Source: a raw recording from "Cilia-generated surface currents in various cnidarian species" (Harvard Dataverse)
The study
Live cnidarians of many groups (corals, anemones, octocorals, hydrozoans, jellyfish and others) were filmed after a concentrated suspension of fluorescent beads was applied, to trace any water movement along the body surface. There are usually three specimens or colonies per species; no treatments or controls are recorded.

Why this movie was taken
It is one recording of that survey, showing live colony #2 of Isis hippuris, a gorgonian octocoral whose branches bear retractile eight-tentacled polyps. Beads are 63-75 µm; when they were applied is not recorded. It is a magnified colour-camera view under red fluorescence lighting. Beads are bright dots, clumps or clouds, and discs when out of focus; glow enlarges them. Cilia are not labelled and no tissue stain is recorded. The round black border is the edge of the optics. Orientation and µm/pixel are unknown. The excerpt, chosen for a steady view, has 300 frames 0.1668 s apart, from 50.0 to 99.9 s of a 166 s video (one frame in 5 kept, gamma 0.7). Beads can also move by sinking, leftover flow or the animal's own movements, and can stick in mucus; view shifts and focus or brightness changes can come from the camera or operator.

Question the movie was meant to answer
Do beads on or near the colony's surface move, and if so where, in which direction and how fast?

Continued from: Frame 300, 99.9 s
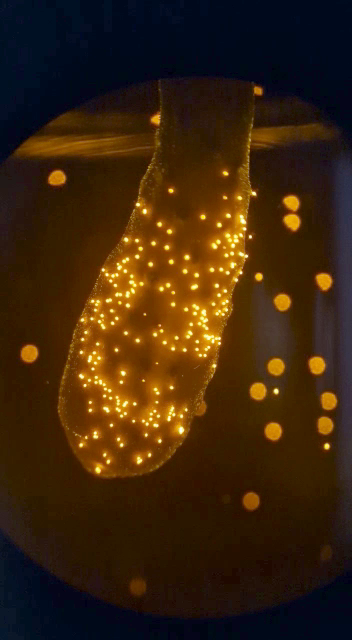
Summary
The subject is a living branch tip of Isis hippuris: coenenchyme, probably sclerite-rich, over a stiff axis, with polyps apparently withdrawn throughout. No tentacles opened and no contraction was seen from 50.0 to 99.9 s; the tip only leaned sideways by about 10 µm or less, carrying its beads, so muscular movement is unlikely to have stirred the water. The coenenchyme, or mucus on it, held most beads to within a few µm. A few slid singly by up to about one bead diameter between about 52 and 77 s, and at about 72.5 s a bead, followed by a dimmer particle, left the flank.

Free water moved. From 50 to about 56 s, beads fanned outward and tipward far from one flank, while blurred beads nearer the camera or vessel ran baseward. From about 64 to 77 s, sharp beads streamed tipward beside the tip. By 83 s they stalled, by 90 s they had turned baseward, and they continued baseward and outward to 99.9 s; a particle off the opposite flank reversed over the same seconds. Speeds reached roughly 0.2 mm/s early and 0.15 mm/s later, scaled from touching beads. Leftover flow or convection probably drove this circulation. Several blurred beads crept outward early, then stopped by 70.5 s, probably lodging on the vessel, so their slowing is weak evidence for drag by the branch.

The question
The movie answers this partly. Most beads on the coenenchyme did not detectably move, typically only about 2 µm in 50 s. A minority slipped at about 2-15 µm/s, mostly toward the nearer rim or tipward, and several stopped against a neighbour, which fits rolling or loosening more than a shared mucus stream. One bead left the flank outward and baseward at about 80 µm/s. Beads off the flank moved at about 20-100 µm/s near the rim and up to 0.2 mm/s farther out, first tipward (55.5-77 s), then outward and baseward (83-99.9 s).

The reversal on both flanks, and slower movement nearest the rim on the flank followed most closely, argue against a steady ciliary current as the main driver. Water slipping past held beads, weak pumping close to the epidermis, and the hidden side of the branch remain untested.

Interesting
1. The coenenchyme retained most beads while nearby water moved and reversed, yet released two particles within about a second, heading baseward while water near the tip ran tipward. Mucus failing, local shear or a ciliary sweep could free them. I am confident they left the flank, not why. The other two colonies' recordings also show most surface beads held. Gentle calibrated flow, stained mucus and a dead or inert branch would separate these causes.

2. Held beads are dense over much of the distal branch, but scarce toward the base. This could reflect regional mucus or cleaning, or simply where beads were applied and settled. The pattern is clear; a biological cause is a weak guess. Repeating with even application and the branch rotated or inverted would test it, and would show whether the slow slips run downhill.

3. No polyp visibly opened in 50 s despite particles on the tissue. Polyps may withdraw after handling, bead contact or bright light, which could also change surface flow. I am fairly sure none opened in view, but unsure why. Filming before and after beads under dim light, with smaller tracers, would test both polyp behaviour and near-surface flow.

